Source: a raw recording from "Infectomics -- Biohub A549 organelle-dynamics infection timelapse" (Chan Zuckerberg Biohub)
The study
The archive films live A549 human lung adenocarcinoma cells carrying fluorescent reporters, by light-sheet fluorescence and label-free imaging, with and without flavivirus infection. With this marker there are 6 uninfected fields (well A2) and 30 fields with Zika virus at MOI 5 (wells A3, A4, B2, B3, B4).

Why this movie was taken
It is one uninfected control field from well A2 (no virus or vehicle added), for comparison with the Zika wells. Left panel: fluorescence, green = TOMM20 (mitochondria), magenta = pAL17 (viral infection reporter). From general knowledge, not the record, such sensors are anchored in the endoplasmic reticulum and move into the nucleus once cut by the viral protease. Right panel: label-free phase of the same field, one plane. 61 frames, 30 min apart, 5 to 35 h after the other wells were infected; 0.227 µm per pixel. Fluorescence is a projection that may not span the cells' full depth, shown at fixed contrast with gamma 0.7; bright parts can saturate. Bleaching, drift and focus are uncorrected. Fields of one well can overlap. The recording was not chosen for its content and may be uneventful.

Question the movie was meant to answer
Without virus, how do the cells, their mitochondria and the reporter signal look and behave over 30 h?

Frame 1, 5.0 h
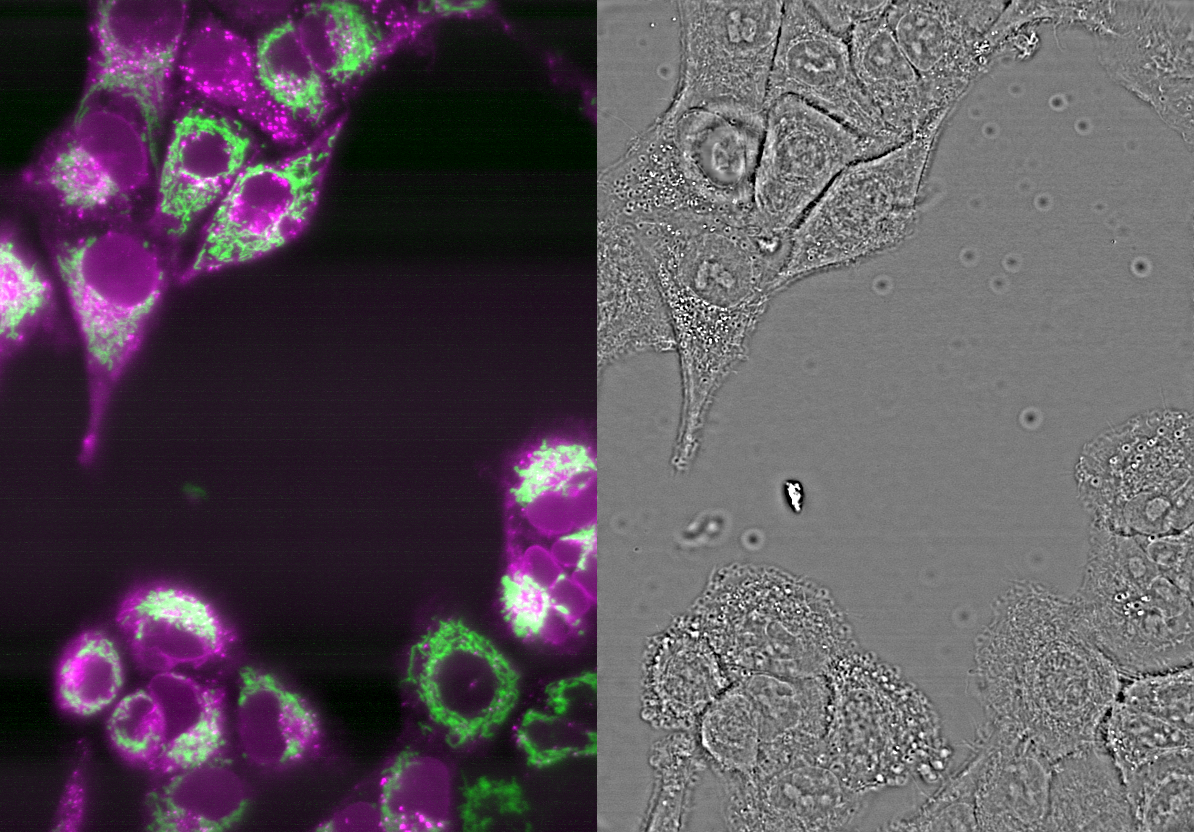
These are A549 cells, a lung adenocarcinoma line with epithelial character, growing as islands separated by bare substrate. TOMM20, a receptor of the outer-membrane complex that imports proteins into mitochondria, outlines the mitochondrial network. That network normally remodels by fusion, fission and transport along microtubules. pAL17 reports infection: in sensors of this kind, viral protease cuts an ER membrane anchor and frees a fragment whose nuclear localization signal takes it into the nucleus [PMC9640912]. With no virus added, this field sets the baseline for both markers, and for growth and movement, over 30 h.

The cells look alive and well spread, with intact nuclei, nucleoli visible in phase, and close contacts within islands. Mitochondria form threads that ring some nuclei and pack to one side of others; where they are dense, individual tubules cannot be resolved. At one island's edge, a cell extends a long tapering process holding reporter but little TOMM20, so its mitochondria stay near the nucleus.

Reporter already fills many nuclei smoothly, and also sits in bright puncta, while a few cells have almost none. Nuclear signal alone therefore cannot mean infection here. A sensor still anchored in membrane should mark the ER and at most the nuclear rim, so smooth filling suggests a soluble form, probably from background cleavage or loss of the anchor; expression is clearly uneven. The puncta could be lysosomes or aggregates. One frame cannot separate these.

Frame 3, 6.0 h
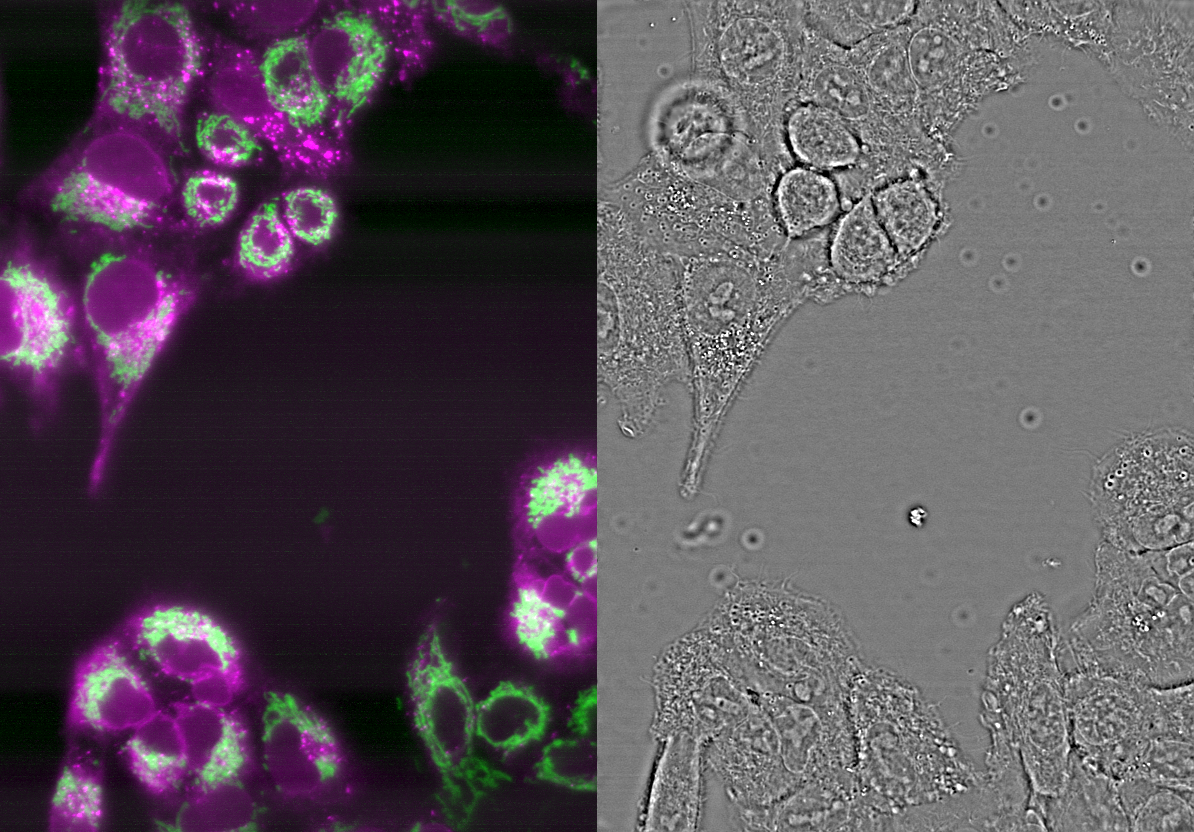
Three cells divide within this hour, so the uninfected culture is actively proliferating. Two neighbours in the upper island round up together by 5.5 h, reducing their long shared border to a point of touch, each with a chromosome plate visible in phase, and by 6.0 h they have become four small daughters. The large cell with a mitochondrial ring and little reporter, in the lower island, moves faster: still flat at 5.0 h, it is two rounded cells trailing retraction fibres at 5.5 h, and by 6.0 h the daughters are respreading, one already elongated.

At metaphase, TOMM20 shows the network broken into short pieces spread through the rounded cytoplasm. In other cells, CDK1 drives this by phosphorylating the fission protein Drp1, which helps share mitochondria between daughters [PMC8595210]. Each daughter here inherits a share, which gathers around its nucleus. Because fragmentation occurs without virus, it cannot by itself signal infection.

A separate rounded cell lies out of focus over the upper island with neither marker visible; it is probably loosely attached or dying rather than mitotic. The non-dividing neighbours keep their nuclear reporter, with no new nuclear filling evident.

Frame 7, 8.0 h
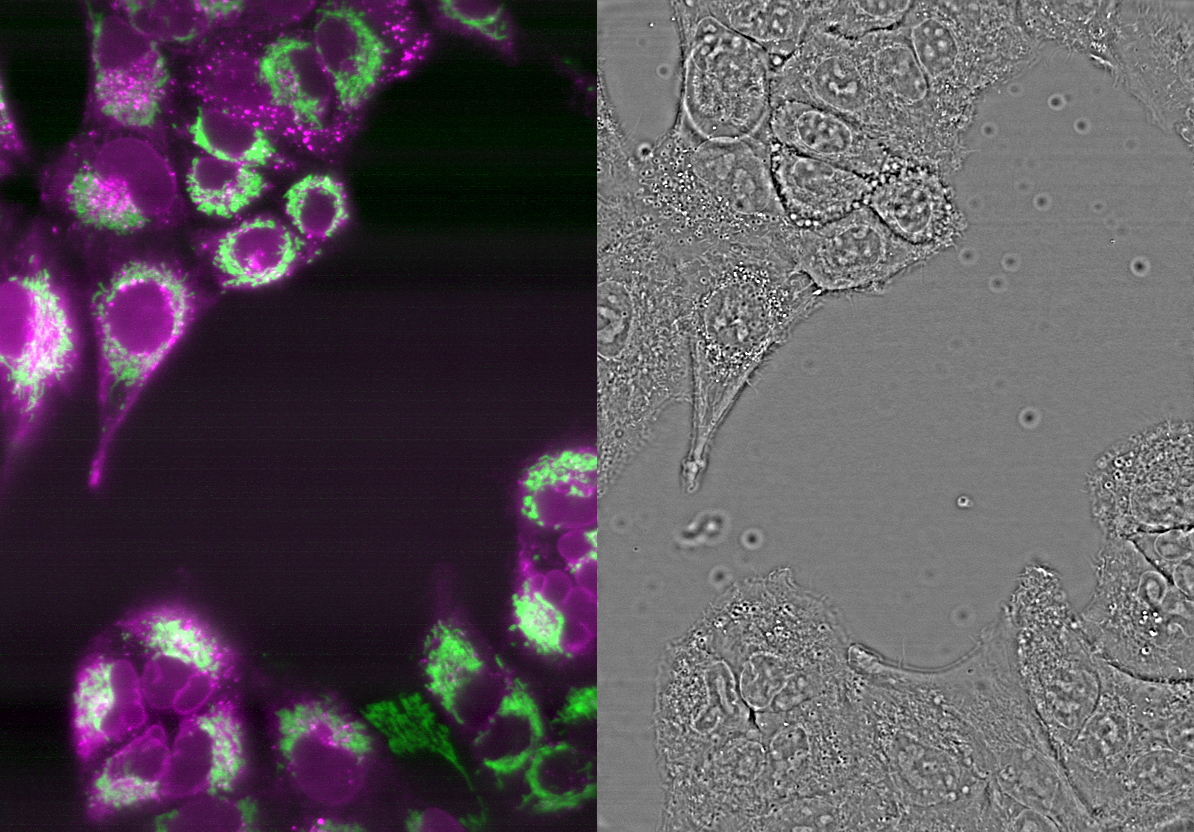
A fourth division takes place in the upper island, the first seen in a reporter-rich cell. From 5.5 to 6.5 h its mitochondria ring a reporter-filled nucleus. At 7.0 h it has rounded amid retraction fibres and the smooth nuclear pool is gone, leaving mottled signal, probably because the nuclear envelope has broken down. By 7.5 h it is two cells, and by 8.0 h the daughter best seen has a smoothly filled nucleus again. Reporter can thus leave and refill a nucleus within about an hour without virus, which suggests that a soluble pool is released and re-imported.

The earlier daughters meanwhile settle into interphase. All four in the upper island nestle against one another with larger nuclei and visible nucleoli, and TOMM20 marks longer, connected threads, as expected if Drp1-driven fission eases and fusion resumes. The edge daughter briefly sends mitochondria toward a spreading corner, then draws them back into a ring; its reporter fills the nucleus only weakly and collects in a juxtanuclear patch, probably Golgi or lysosomal.

In the tapered cell, mitochondria shift from one side of the nucleus to a fuller ring while its process stays put.

Below, flat cells spread across the gap and join the two lower islands by about 7.0 h; a smooth, concave edge at 8.0 h suggests contractile tension. No non-dividing cell shows clear new nuclear filling.

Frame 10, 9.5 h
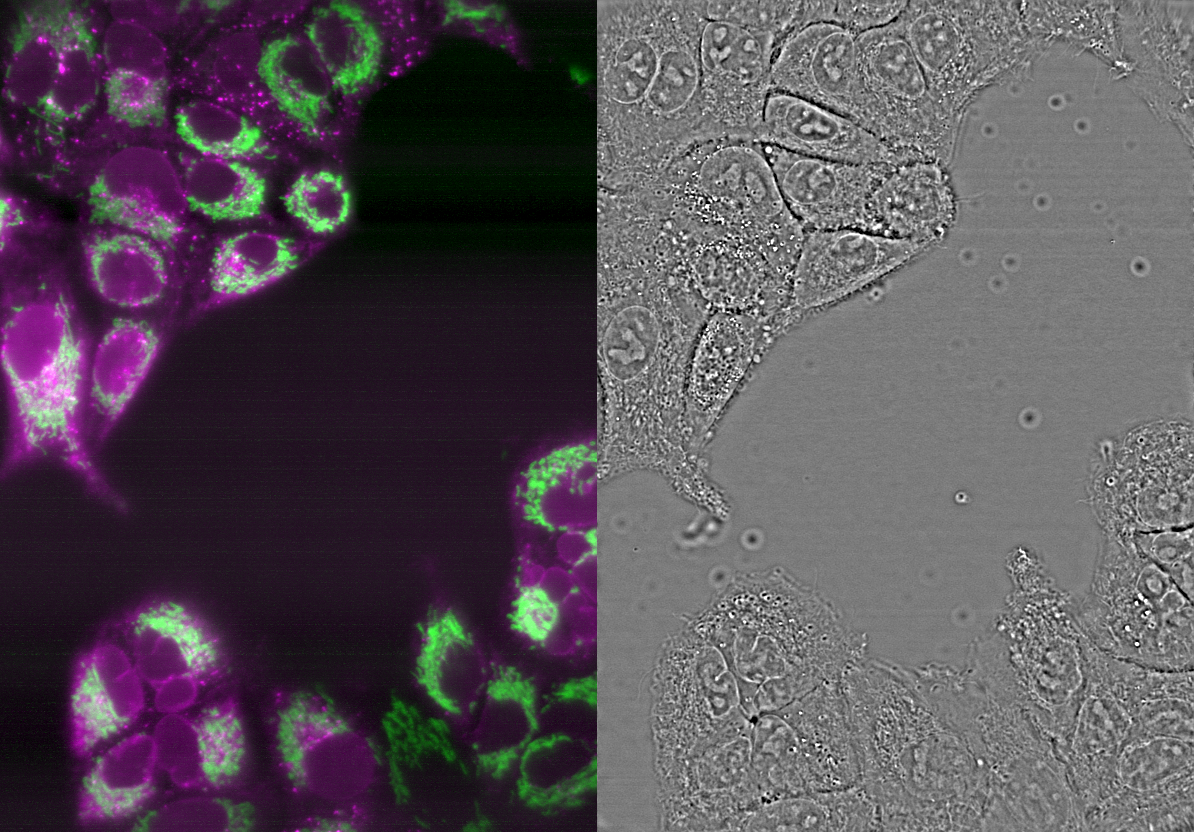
The tapered cell enters mitosis and divides, so proliferation continues without virus. By 8.5 h its process has thinned to a fine strand, and its smooth nuclear reporter has become a mottled zone with puncta, probably because the nuclear envelope has broken down and let the soluble pool out. At 9.0 h two rounded daughters sit end to end, and by 9.5 h they are flattening, each with mitochondria encircling its nucleus. Reporter fills the upper daughter's nucleus smoothly again by 9.5 h, an hour after it was seen dispersed, while the lower daughter's is still mottled. That fits gradual re-import of a soluble form already made, and repeats what the cell dividing at 7.0 h showed. My earlier reading of this cell's mitochondrial ring as unrelated to division needs caution: it may have been preparation for mitosis, since the 7.0 h cell also had a ring beforehand.

Its left-hand neighbour now extends its own process, with mitochondria entering the base. A flat cell with two close nuclei inside one mitochondrial network, probably binucleate, spreads over a gap in the upper island by 9.0 h. Between the lower islands, the taut concave edge becomes irregular, suggesting tension gives way to protrusion.

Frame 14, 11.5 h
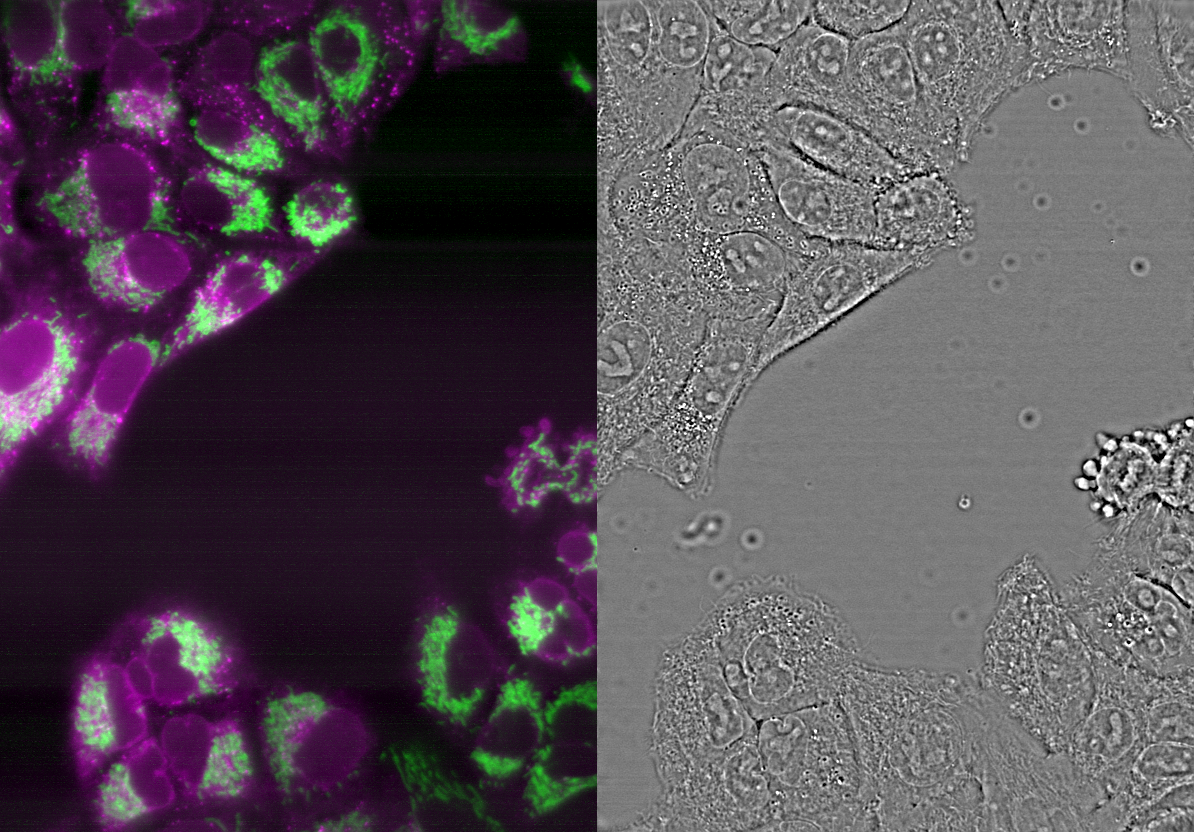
A cell at the edge of the right-hand lower island divides, so proliferation without virus continues. It is still flat at 10.5 h, is rounded with condensed chromosomes by 11.0 h, and by 11.5 h is pinched into two halves with TOMM20-labelled fragments in both. Blebs crowd its outer pole. Polar blebbing is known to vent cortical pressure while the furrow contracts, so with two separating halves this is more likely cytokinesis than apoptosis.

The tapered cell's daughters meanwhile polarise. Their mitochondrial rings open and gather on one side of each nucleus; the lower daughter, its nucleus smoothly filled with reporter from 10.0 h, elongates along the margin, sending mitochondria toward its free end.

The neighbour withdraws its mitochondria-bearing process by about 10.5 h, so that extension was exploratory, and the lower daughter's tail now occupies the same corner. The edge daughter stretches along a taut, concave margin, probably under actomyosin tension. Interphase cells show no clear new nuclear filling.

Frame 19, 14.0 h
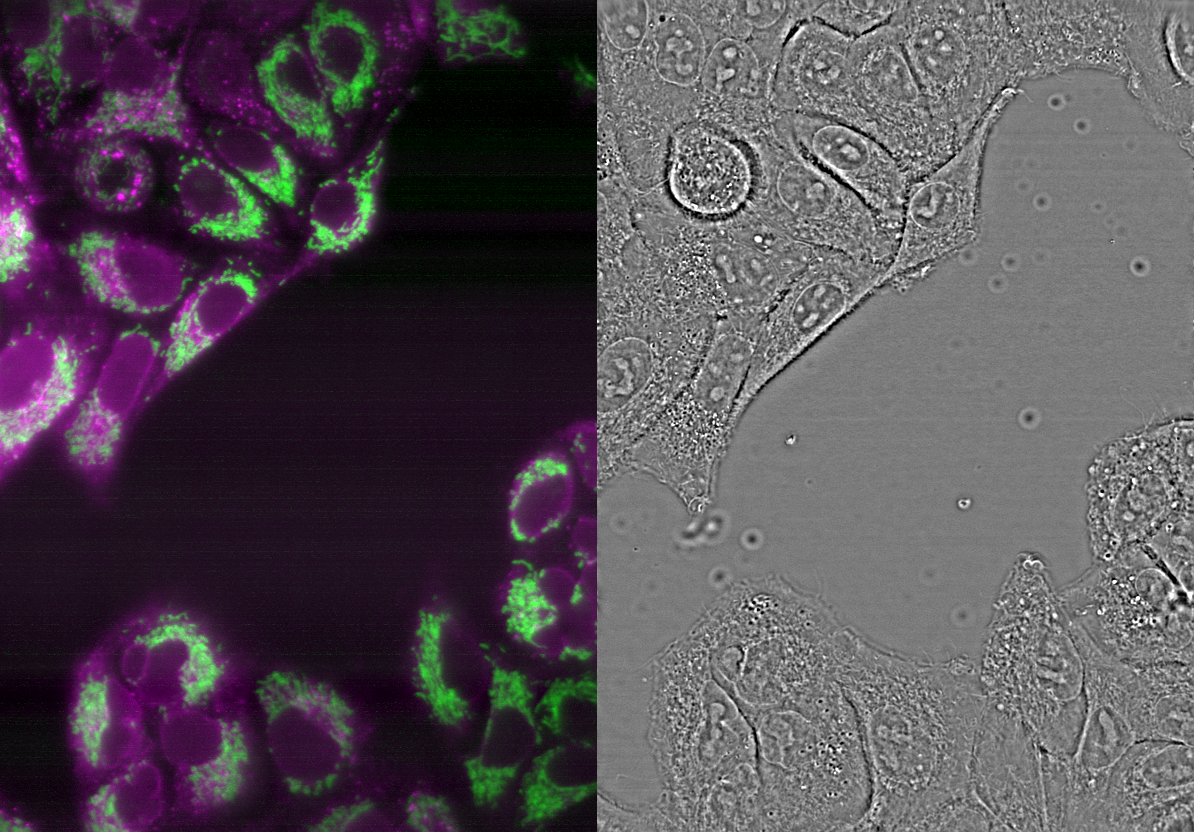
A large cell inside the upper island enters mitosis, repeating the sequence seen in the tapered cell. From 12.0 h its mitochondria spread from one side into a fuller ring around a still smooth, reporter-filled nucleus. By 13.5 h that smooth nuclear pool is gone, leaving mottled signal and puncta, probably after nuclear envelope breakdown. By 14.0 h the cell is a tight sphere, its dim TOMM20 fragments at the periphery, probably excluded from the spindle region. This third reporter-rich case strengthens the idea that the ring can precede division. A flat cell in the left lower island is also drawing its mitochondria around its nucleus, but it remains in interphase.

The blebbing pair was indeed completing cytokinesis: by 12.0 h blebs have subsided, and the visible daughter has a mitochondrial ring and a nucleus again holding reporter.

At the upper island's tip, a cell probes the open substrate by 13.0 h, then reorients. By 14.0 h it stretches along the margin, mitochondria entering its new process, as microtubule transport would allow. Interphase nuclei show no clear new filling.

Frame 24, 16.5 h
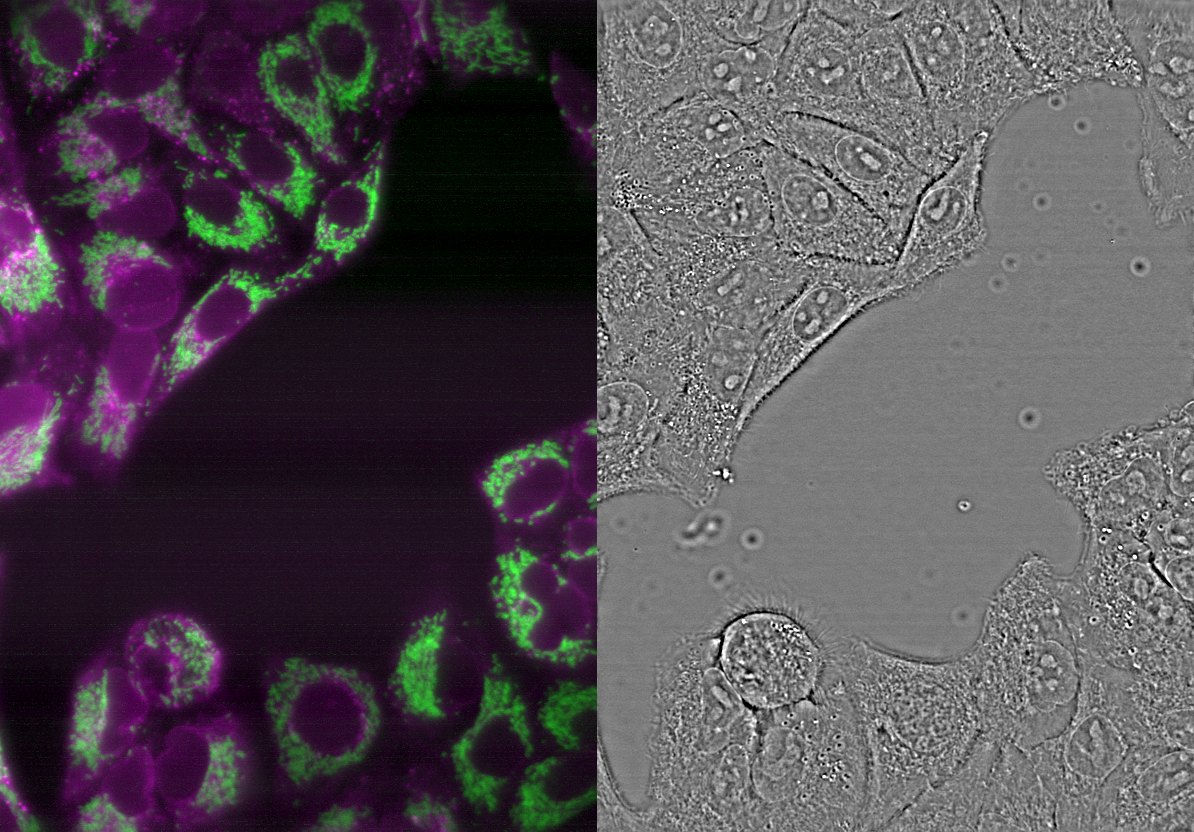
The upper-island sphere completes division within half an hour: by 14.5 h it is two daughters, each with TOMM20 fragments around a nucleus regaining reporter. They flatten by 15.0 h, nuclear reporter becomes smooth, and their mitochondria then gather largely to one side, another recovery after mitosis that probably reflects re-import of soluble reporter.

Another cell, in the left lower island, enters mitosis between 16.0 and 16.5 h, rounding up amid fine retraction fibres, its mitochondria scattered and its smooth nuclear pool lost. Its mitochondria stayed in a one-sided crescent until then, while its flat neighbour has held a full ring since about 15.5 h and is still flat. So a full ring is not required before division; whether it foretells one remains open.

At the right-hand lower island, a cell protrudes into the gap by 15.0 h, its mitochondria concentrated toward the leading side. Mitochondria also now line the thin process along the upper margin. Non-dividing cells show no clear new nuclear filling.

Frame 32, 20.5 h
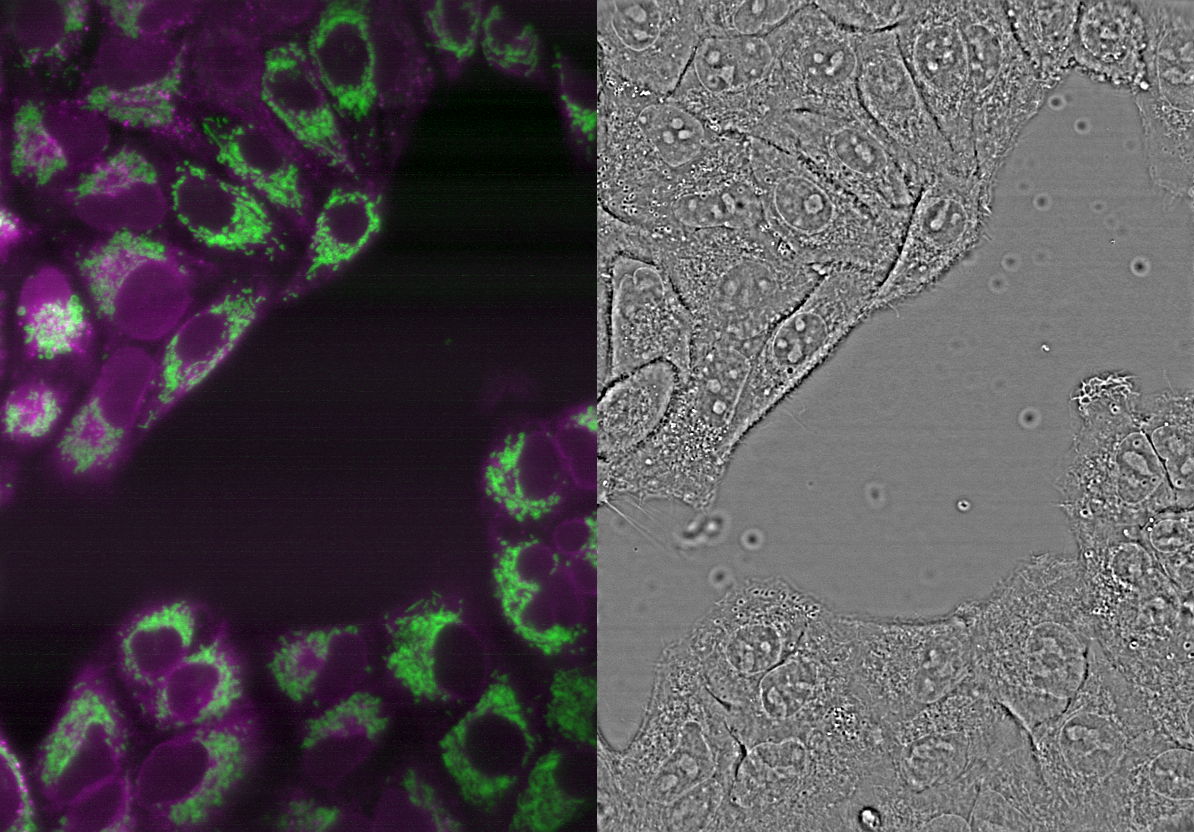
Proliferation without virus continues. The left lower island's sphere is two blebbing daughters by 17.0 h; by 18.0 h they have respread, with crescent-shaped networks around reporter-filled nuclei. Beside it, the flat cell with the mitochondrial ring has itself rounded up by 17.0 h, its TOMM20 fragmented and nuclear pool dispersed, and two daughters replace it by 17.5 h. Its full ring formed about 1.5 h before rounding, so a ring can precede mitosis, though the first sphere shows it is not required.

A cell at the upper island's right tip rounds by 19.0 h and becomes two cells by 20.0 h. Two reporter-bright cells at its left border round around 17.5 to 18.0 h and at 20.0 h; they probably divided, with sisters outside the field. The first settles with reporter back in its nucleus by 19.0 h but stays compact, its mitochondria in a dense clump.

Reporter puncta have thinned: their density over the cells holds until about 11 h, then falls to roughly a third by 20 h while smooth nuclear signal remains. That suggests the cells are clearing or no longer making this pool, if the puncta are lysosomes or aggregates.

Between the lower islands, cells spread forward and fill much of the concave gap. A blebby protrusion without visible mitochondria appears on the right-hand island at 20.5 h, perhaps a retracting edge. Non-dividing cells show no clear new nuclear filling.

